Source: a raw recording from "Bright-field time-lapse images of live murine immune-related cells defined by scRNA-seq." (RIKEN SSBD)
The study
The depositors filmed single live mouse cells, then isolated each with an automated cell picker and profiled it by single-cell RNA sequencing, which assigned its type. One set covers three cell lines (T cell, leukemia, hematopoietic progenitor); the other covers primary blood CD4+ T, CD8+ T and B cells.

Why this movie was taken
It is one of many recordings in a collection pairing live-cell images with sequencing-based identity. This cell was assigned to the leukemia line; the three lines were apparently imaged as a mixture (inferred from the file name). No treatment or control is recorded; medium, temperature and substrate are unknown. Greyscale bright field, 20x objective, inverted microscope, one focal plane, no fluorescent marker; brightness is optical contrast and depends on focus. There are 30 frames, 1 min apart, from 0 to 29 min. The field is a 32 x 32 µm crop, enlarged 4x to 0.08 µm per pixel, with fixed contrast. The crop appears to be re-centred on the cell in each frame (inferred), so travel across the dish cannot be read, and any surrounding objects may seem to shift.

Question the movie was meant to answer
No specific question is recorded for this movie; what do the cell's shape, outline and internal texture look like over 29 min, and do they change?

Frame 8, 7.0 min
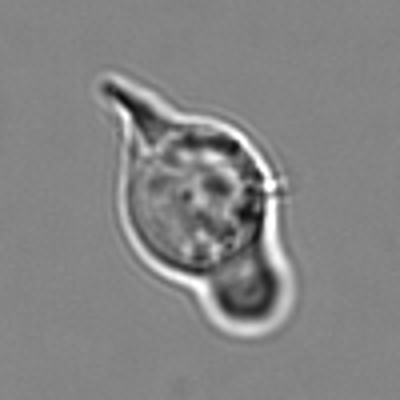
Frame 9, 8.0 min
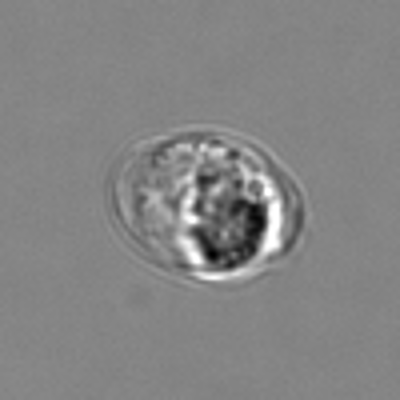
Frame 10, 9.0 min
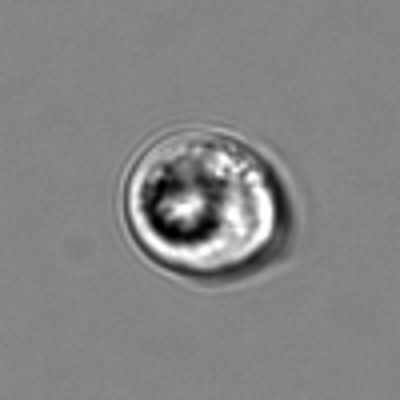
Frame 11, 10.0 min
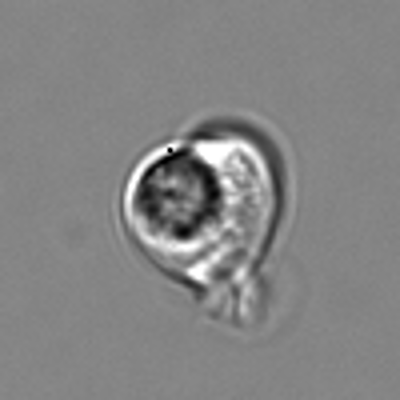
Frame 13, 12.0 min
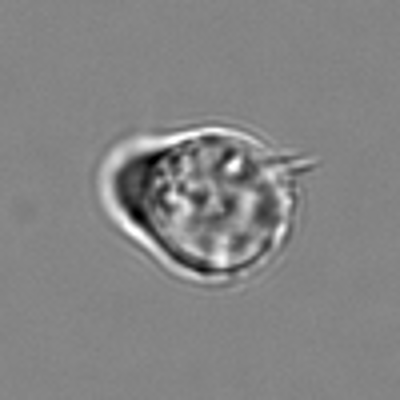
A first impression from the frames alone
Cell may rear up on its anchored lobe and fall to the other side, reversing direction without rebuilding polarity. Seen: at 7 min the body and spike lie on one side of the lobe, and by 13 min the body lies on nearly the opposite side. At 8-11 min the thick bright halo is replaced by a thin or dark margin, and a dark compartment about 6 µm wide sits inside the outline. At 9 min this compartment is a dark ring with a bright centre. At 12 min the body rim is still faint while the lobe side has its thick halo again, and by 13 min the halo surrounds the whole cell. My notes place the compartment and the re-emerging lobe at the same dish position within about 3 µm. Established: bright-field edge contrast depends on height relative to focus, and leukocyte uropods can be adhesive. Inference: the body lifted out of plane, so the lobe was seen end-on beneath it with the body acting as a lens, then settled on the far side. This would be a three-dimensional turn about the rear, different from turning by growing a new front. The notes describe a swing over the lobe; the ordered contrast change adds a rise and a descent. Lobe resorption and regrowth, or passive tipping by fluid, remain possible.

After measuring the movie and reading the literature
Leukemia cell may tip over its tail
In one movie, one mouse leukemia cell went from one side of its small rear lobe to nearly the opposite side within about six minutes, and its optical contrast suggests that the main body lifted off the dish and passed above the lobe, although height was never measured directly.

What cannot be tested comes first: there is no z-stack, marker, neighbour or flow record, so height, lobe identity and driving force are inferred. The case is one event in one of six cells; five other movies, three of leukemia cells, show nothing like it, and only one of those has a comparable lobe.

The cell has a granular body and an organelle-poor lobe at one end. At 7 min the body lies above-left of the lobe; by 13 min it lies right and below. I registered the re-centred crop on background texture and a speck (chained and direct shifts agree within 0.32 µm). The body travelled 18-19 µm from 7 to 12 min; the lobe slid 5-7 µm, so it is at most loosely held. The lobe-to-body direction turned about 140°. Their horizontal separation fell from 7.7 µm to 2.4-3.8 µm at 8-10 min, then recovered, and projected area fell from 229 to 137 µm² and came back to 208. A swing in the plane would not shorten the cell.

The bright halo collapsed only at 8-11 min, partly at 12, and the rim turned dark. A background speck did not change, and at 9 and 10 min the lobe side stayed bright-rimmed while the far side was dark (+23/-46, +9/-9). Stage drift would not do both. At 11 min, however, the lobe side was also dark (-48), which I cannot explain; the lobe may have lifted or rolled then.

An unfitted optical model at one fixed focus reproduces both the lying and the raised appearance. A lobe on top, or a raised cell without a lobe, even with a dense inclusion, gives a bright centre and not a dark one. The sign pattern survived most aperture and index changes, but the bright interior vanished at objective NA 0.45, and the upright match fails at other focal planes.

Could the recording have made this? Cropping, enlargement and fixed contrast cannot create a transient sign reversal on one side of one cell. But one focal plane collapses height, and 1 min sampling leaves the passage unfollowed, so lobe regrowth remains possible.

I favour a body that rose over a low lobe and settled beyond it (about 70%). Active drive, adhesion and 'without rebuilding polarity' are not shown; fluid tipping would look similar. Protrusions and trailing fibres only fit the lobe being the rear afterwards.

The record says nothing of this. Nearest in print is PMC3212573: Dictyostelium held by the tail with a free, waving body. What is left as new is passage over the tail to a new direction, in one leukemia cell.

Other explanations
1) Lobe resorbed and regrown (about 15%). For: 1 min sampling, no marker, and the 11 min frame. Against: a compartment is traceable each minute (steps up to 3.1 µm); simulated raised cells without a lobe have a bright centre, also with a dense inclusion at the bottom, middle or top (+0.01 to +0.32 in all settings). A floor-level cell with a low inclusion does give a dark centre (-0.07 to -0.10 at z=7) but its margin is weakly bright in five of six settings (-0.01 with NA 0.45), not dark. The inclusion was modelled with one size and index step.
2) Whole cell detached and rolled, lobe included (about 10%; a variant with similar geometry). For: dark lobe side at 11 min and lobe slide. Against: compartment stays low-focus in sign at 8-10 and 12 min.
3) Stage focus drift (under 5%). Against: unchanged speck (though it could lie in the optics) and two signs in one frame.
4) Lobe over the body (under 5%). Simulated centre is bright at every focus (+0.28 to +0.41).
5) In-plane swing (under 5%). Lobe-body distance would not shorten.
6) Fluid tipping instead of active movement: concerns the driver, cannot be excluded at all. For: after the event travel keeps one general direction, as flow would give. Against: protrusions at the moving end.

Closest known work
PMC3212573 (opened) is the nearest: Dictyostelium cells attached only at the tail while the rest moves freely in suspension, some 'waving' right and left; 5-10% of wild type, 83% of talinB-null. Same: rear held near the surface, body off it and swinging. Differs: an amoeba, tail said not to move (here the lobe slid 5-7 µm), and no passage over the tail with resettling in a new direction in the passages read. What is left as new is that overhead reversal, and its occurrence in one mammalian leukemia cell.
PMC7010256 (opened): human chronic lymphocytic leukaemia cells filmed every 110 s with front and uropod polarity. Same: polarised leukemia cells. Differs: 2D tracking, no lifting in the passages read.
PMC5614560 (not opened, abstract): HL-60 protrusions and direction changes in collagen in 3D; turning through protrusions.
PMC2808253, PMC3808352 (not opened, abstracts): uropod stability and retraction; no tip-over in the abstract.

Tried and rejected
First lobe detector picked the cell flank in several lying frames; replaced by a residual outside a body disc and checked with a second darkness tracker. Speck finder failed when the speck was off-crop or near the edge; those frames were left out of the focus check. Coarse simulation refined, then given a no-lobe-with-inclusion rival and aperture and index changes. Focus drift, lobe-on-top and in-plane swing disfavoured. Went against the reading: dark lobe side at 11 min, lobe slide of 5-7 µm, model failures at z=10 and z=4-5 and a weak interior at NA 0.45, no repeat in 5 movies. Not testable: flow, lobe identity, front identity, true height.

